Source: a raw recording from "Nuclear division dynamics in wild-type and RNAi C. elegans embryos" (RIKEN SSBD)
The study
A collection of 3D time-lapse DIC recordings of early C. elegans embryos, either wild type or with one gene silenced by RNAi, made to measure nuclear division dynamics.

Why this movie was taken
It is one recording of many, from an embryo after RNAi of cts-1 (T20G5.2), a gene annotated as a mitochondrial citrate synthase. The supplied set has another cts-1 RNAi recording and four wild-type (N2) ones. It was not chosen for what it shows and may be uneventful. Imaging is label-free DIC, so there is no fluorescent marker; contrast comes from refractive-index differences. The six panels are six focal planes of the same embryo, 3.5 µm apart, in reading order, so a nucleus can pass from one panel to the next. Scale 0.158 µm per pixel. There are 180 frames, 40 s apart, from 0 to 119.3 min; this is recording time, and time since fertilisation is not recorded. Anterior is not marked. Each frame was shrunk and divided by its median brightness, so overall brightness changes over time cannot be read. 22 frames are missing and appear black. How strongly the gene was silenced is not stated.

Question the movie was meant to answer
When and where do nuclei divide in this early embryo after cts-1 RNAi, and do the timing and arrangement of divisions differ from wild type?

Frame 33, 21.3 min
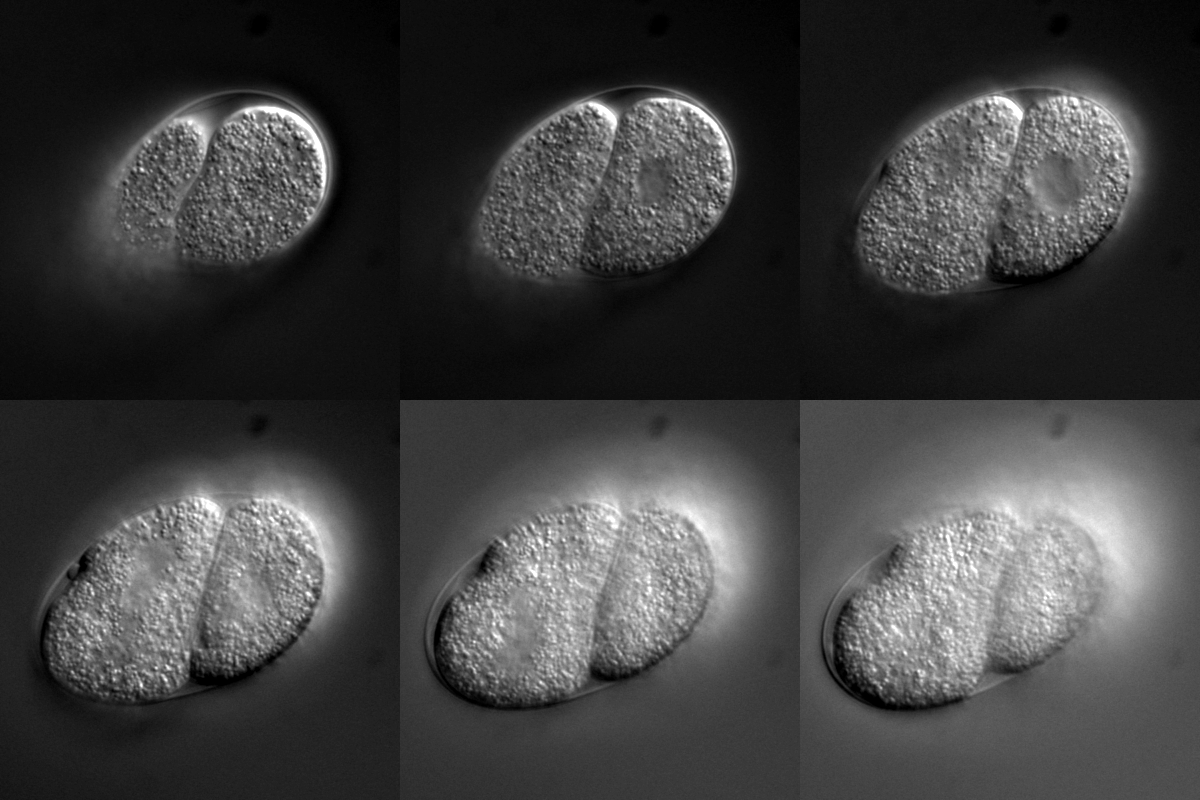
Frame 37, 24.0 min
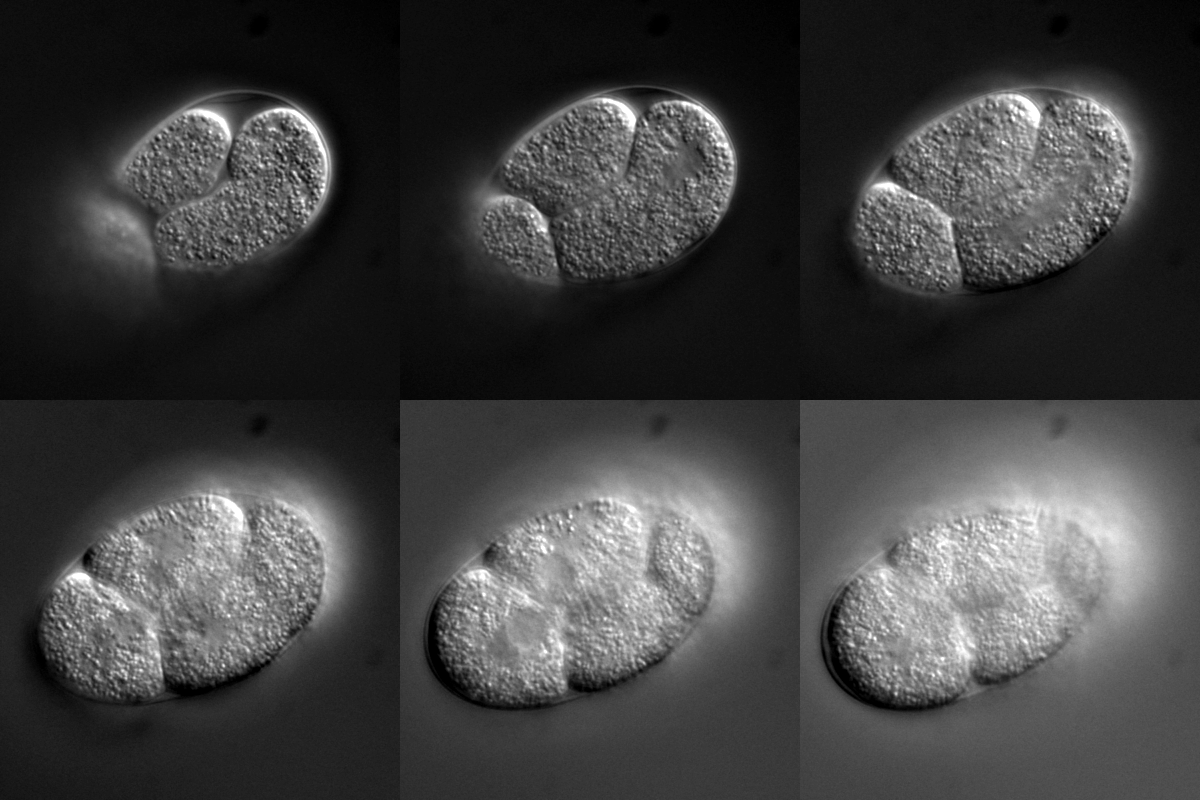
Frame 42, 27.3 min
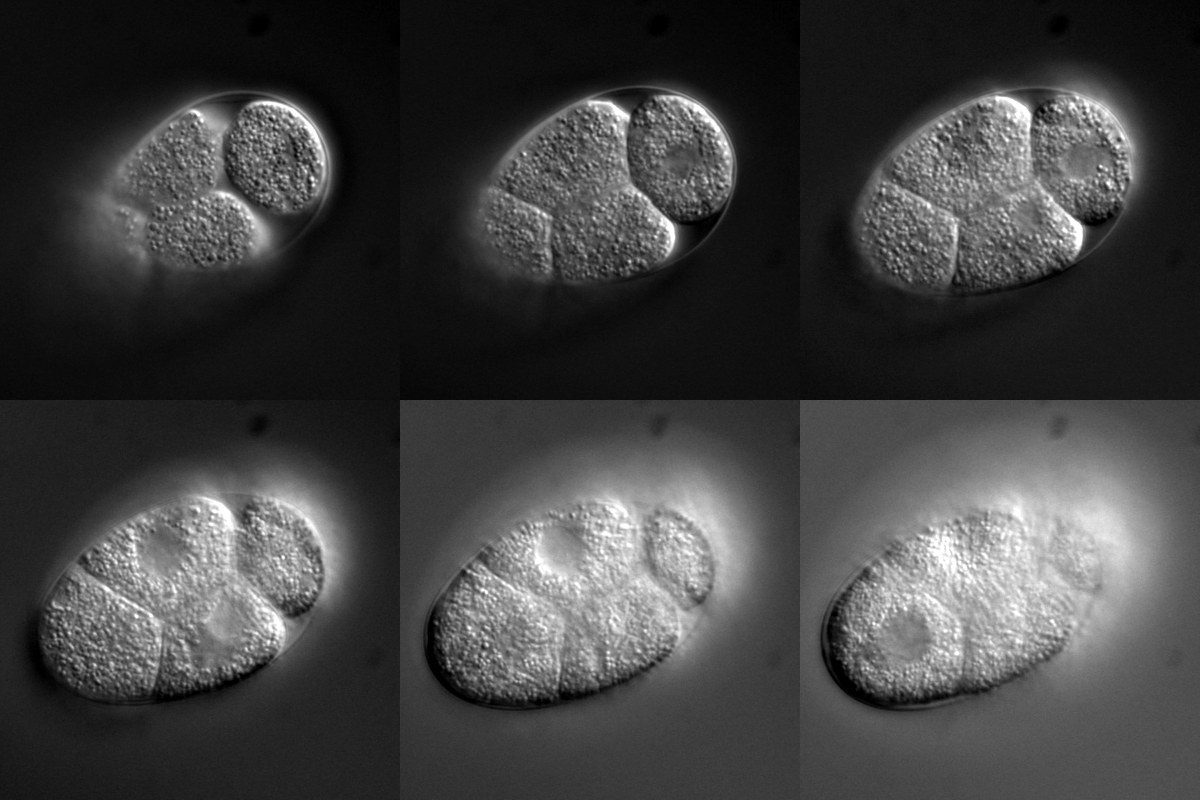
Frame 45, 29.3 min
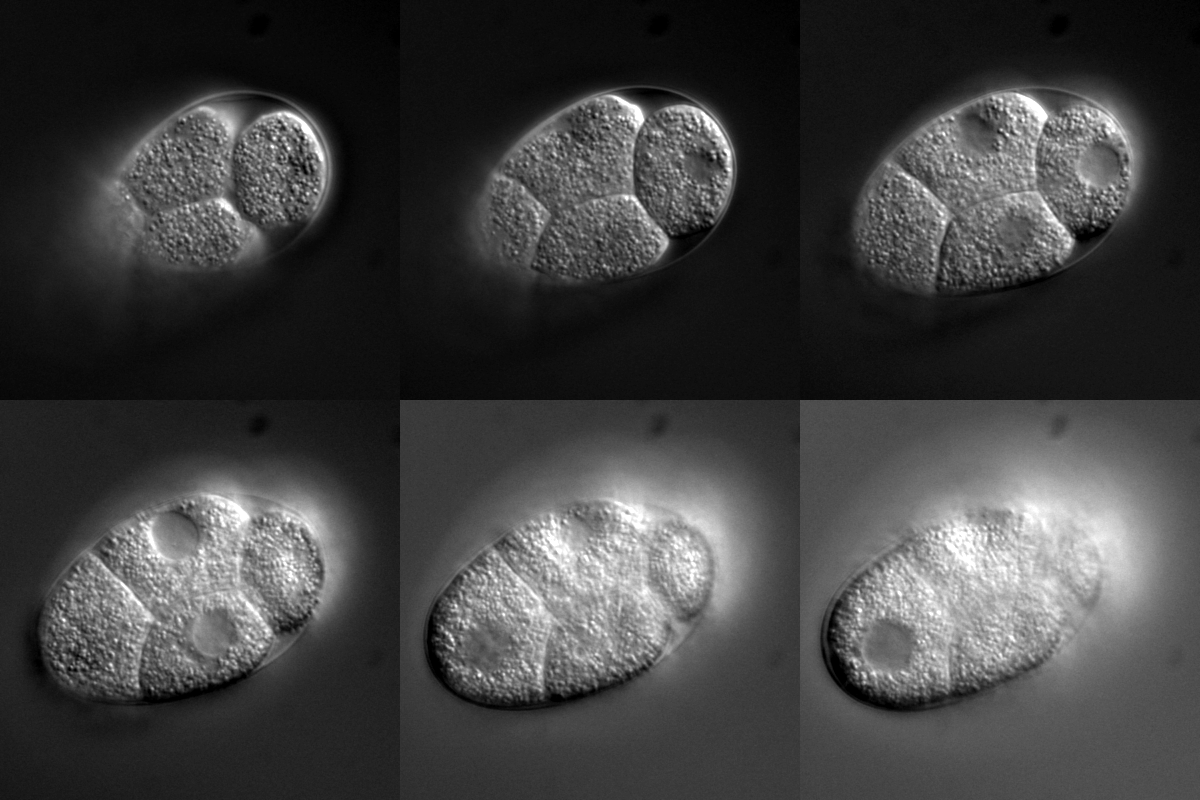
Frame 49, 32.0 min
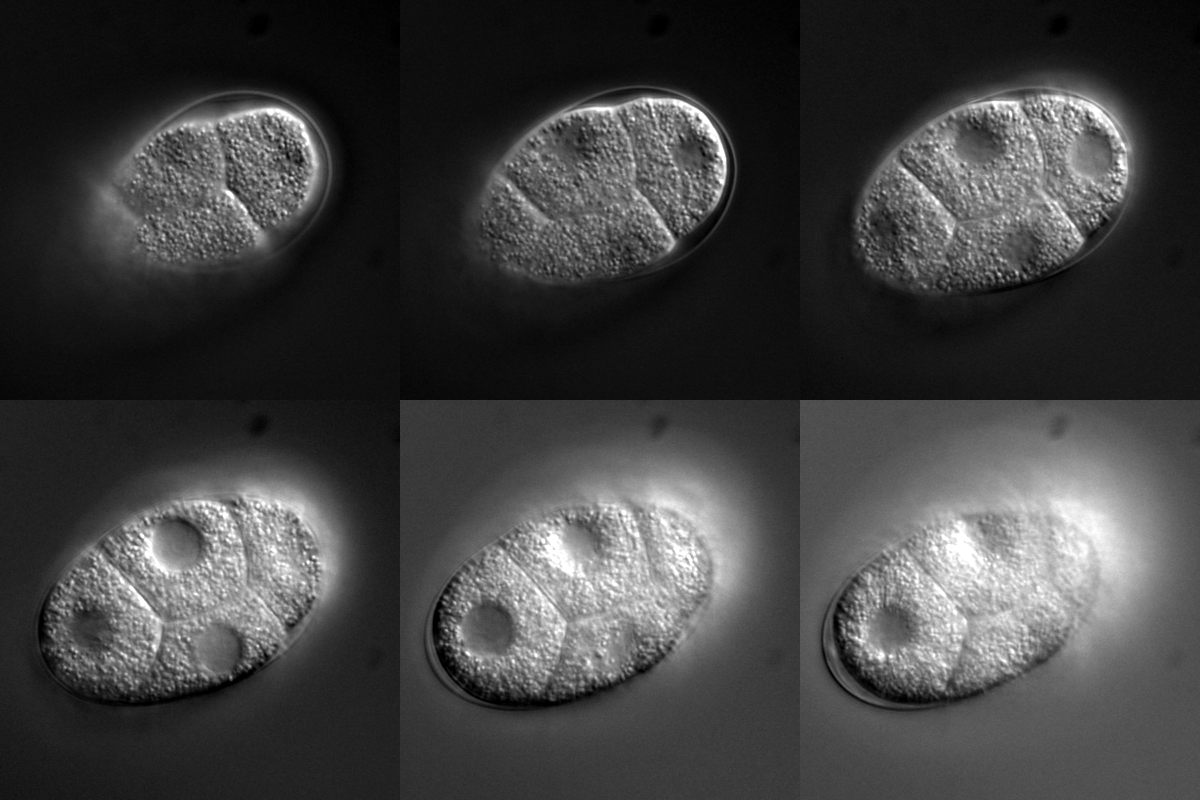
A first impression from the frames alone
The AB clock slows progressively, not uniformly, after cts-1 RNAi. AB-type cleavages near 22, 38, 56, 79 and 111 min give cycles of about 16, 17, 23 and 32 min. The N2 recordings give roughly 13-15, 14-16, 17-19 and 24-27 min, while the zygote-to-AB interval is near normal. A cooler stage should stretch all cycles in proportion, so a deficit that appears after the first cycle suggests something that runs down: maternal CTS-1, citrate or ATP, or a checkpoint that engages later. The timing excess is measured; the cause is inference. Only two cts-1 embryos exist, they differ in severity, and the N2 movies come from another year.

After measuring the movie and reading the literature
After cts-1 RNAi, later cell cycles slow most
In two of two worm embryos treated with RNAi against a mitochondrial citrate synthase gene, cell cycles were slow from the start and later cycles were delayed by a larger factor than early ones, but small size in one embryo and unrecorded temperature leave the cause open.

What could not be tested comes first: there is no same-day, temperature-matched or size-matched wild type, no control RNAi and no readout of CTS-1 or ATP. The cause is therefore open.

AB-lineage cleavages are nearly synchronous, so each round can be timed. I scored early furrows by eye, checked later ones where pictures allowed, and took rounds from AB2 onward from a motion signal that peaks at cleavage.

In the main cts-1 RNAi embryo the intervals from zygote cleavage are 15.3, 15.2, 18.2, 23.2 and 32.8 min; four wild-type embryos average 13.4, 13.6, 15.1, 17.2 and 25.3. The ratios are 1.14, 1.12, 1.21, 1.35 and 1.30. The first reader was right that slowing is unequal, but wrong that the first interval is near normal, and 'progressive' fits poorly: the excess rises through the middle rounds, then levels.

One constant factor (1.25), as a cooler stage might give, misses by up to 1.9 min in this embryo and by 0.7 at most in 4 of 4 wild types (2.1 and 0.9 with motion peaks alone). The second cts-1 embryo goes from 1.32 to 1.59 in plainly identified cells, then to 2.16 if furrows at 80-82 min are the next AB round. A weak motion peak at 105 min may be the following round; if so, its ratio is about 1.46 and the slowing there is not steadily growing either. So non-uniform slowing stands in 2 of 2 embryos, a steady run-down in neither with confidence.

Embryo size is a serious confounder. The main embryo is the smallest of six. Published size scaling (PMC4309120) would predict roughly its early excess, and its overall steepness, by my rough arithmetic about 0.28, is close to the published wild-type 0.27. The second embryo is about as large as a normally timed wild type, so size is unlikely to explain it; sickness, light damage or low oxygen could.

Averaging over planes and cells, and missing frames, can shift a peak by about a minute. That could blur the early ratios but not create the 6 and 7.5 min excess of the last two main intervals.

The record holds no timing results and no paper on cts-1 RNAi and embryonic cycle length surfaced. Non-uniform change of tempo is known, for oxygen in flies (PMC4670008) and for ima-3 RNAi in worms. What is new is this gene, in two embryos. The deciding test is size- and temperature-matched lineaging of several embryos, plotting the ratio against round.

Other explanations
Probabilities are for a contribution and can overlap.
1. Constant cooler stage (0.1 as sole cause). For: file names suggest 2003 for N2 and 2004 for cts-1; temperature is unrecorded. Against: residuals up to 1.9 min versus 0.7 in N2; two cts-1 files with one date differ greatly. Perfectly uniform thermal scaling is itself an assumption (PMC8377445, abstract only).
2. Temperature falling during recording (0.15). For: could bend the curve in main. Against: would need a large fall within the first 50 min of cts-1_02 (1.32 to 1.59). Not testable.
3. Small embryo (0.35 as contributor in main). For: axes 314 x 197 px against 320-360 x 220-246 in N2, about 0.68 of mean N2 volume by length x width squared (my arithmetic). With the published wild-type exponent 0.27 this predicts a uniform factor near 1.11, close to main's early excess. Small ima-3 RNAi embryos have a steeper exponent, 0.39 (PMC4309120). My rough exponent from first to last interval is about 0.28 in main and 0.23 in N2, so main is no steeper than published wild type, which speaks against an abnormal shape. Against: cts-1_02 (348 x 213 px) is about as large as N2 other5 (320 x 220), which has normal timing. Masks are approximate.
4. General sickness, light damage or low oxygen (0.25). For: cts-1_02 loses motion late. Against: 4 of 4 N2 under the same interval and length do not slow.
5. Scoring, averaging or round-identity error (0.05 for main, 0.3 for the last rounds of cts-1_02). The motion signal averages four planes and all cells, so asynchrony or cells outside those planes can move a peak; black frames fall near the main AB2 and AB8 events. Errors of about 1 min would not remove the 5-8 min excess in the two latest main rounds. N2 other5 and other6 late rounds rest on peaks only.

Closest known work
Nearest opened: PMC4309120 (matched passages). C. elegans AB cycle duration lengthens as a power of cell volume, and small ima-3 RNAi embryos lengthen more steeply. Same: stage-dependent AB lengthening after RNAi, by DIC. Differs: gene, and tied to size. Left as new: only the cts-1 instance in two embryos, one of them not small.
PMC4670008 (opened at matched passages): in Drosophila, oxygen changes development non-uniformly while temperature scales it uniformly. Differs: species, stages, oxygen rather than a gene.
PMC12394406 (only reference-list text returned; abstract): temperature scaling of early cycles, including Caenorhabditis.
PMC8377445 (abstract only): developmental intervals scale differently with temperature in frog and fly.
PMC2765634 (abstract only): atad-3 RNAi, mitochondrial defects and embryonic lethality; abstract gives no cycle lengths.
No paper on cts-1 RNAi and embryonic cycle timing surfaced.

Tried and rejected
Smooth-area index as sole clock: noisy in early rounds and in cts-1_02, where it also has a trough near 60 min that I did not assign. Motion peak for P0 in other4: black frames distort it; furrow used. Spliced or repeated frames: no duplicates found. Timing of P2, EMS and E cycles and of mitosis itself: not measured to useful precision at 40 s. Extra picture sheets for N2 late rounds failed at the picture limit. 'Arrest before AB8' in cts-1_02: dropped because of the 105.2 min peak.

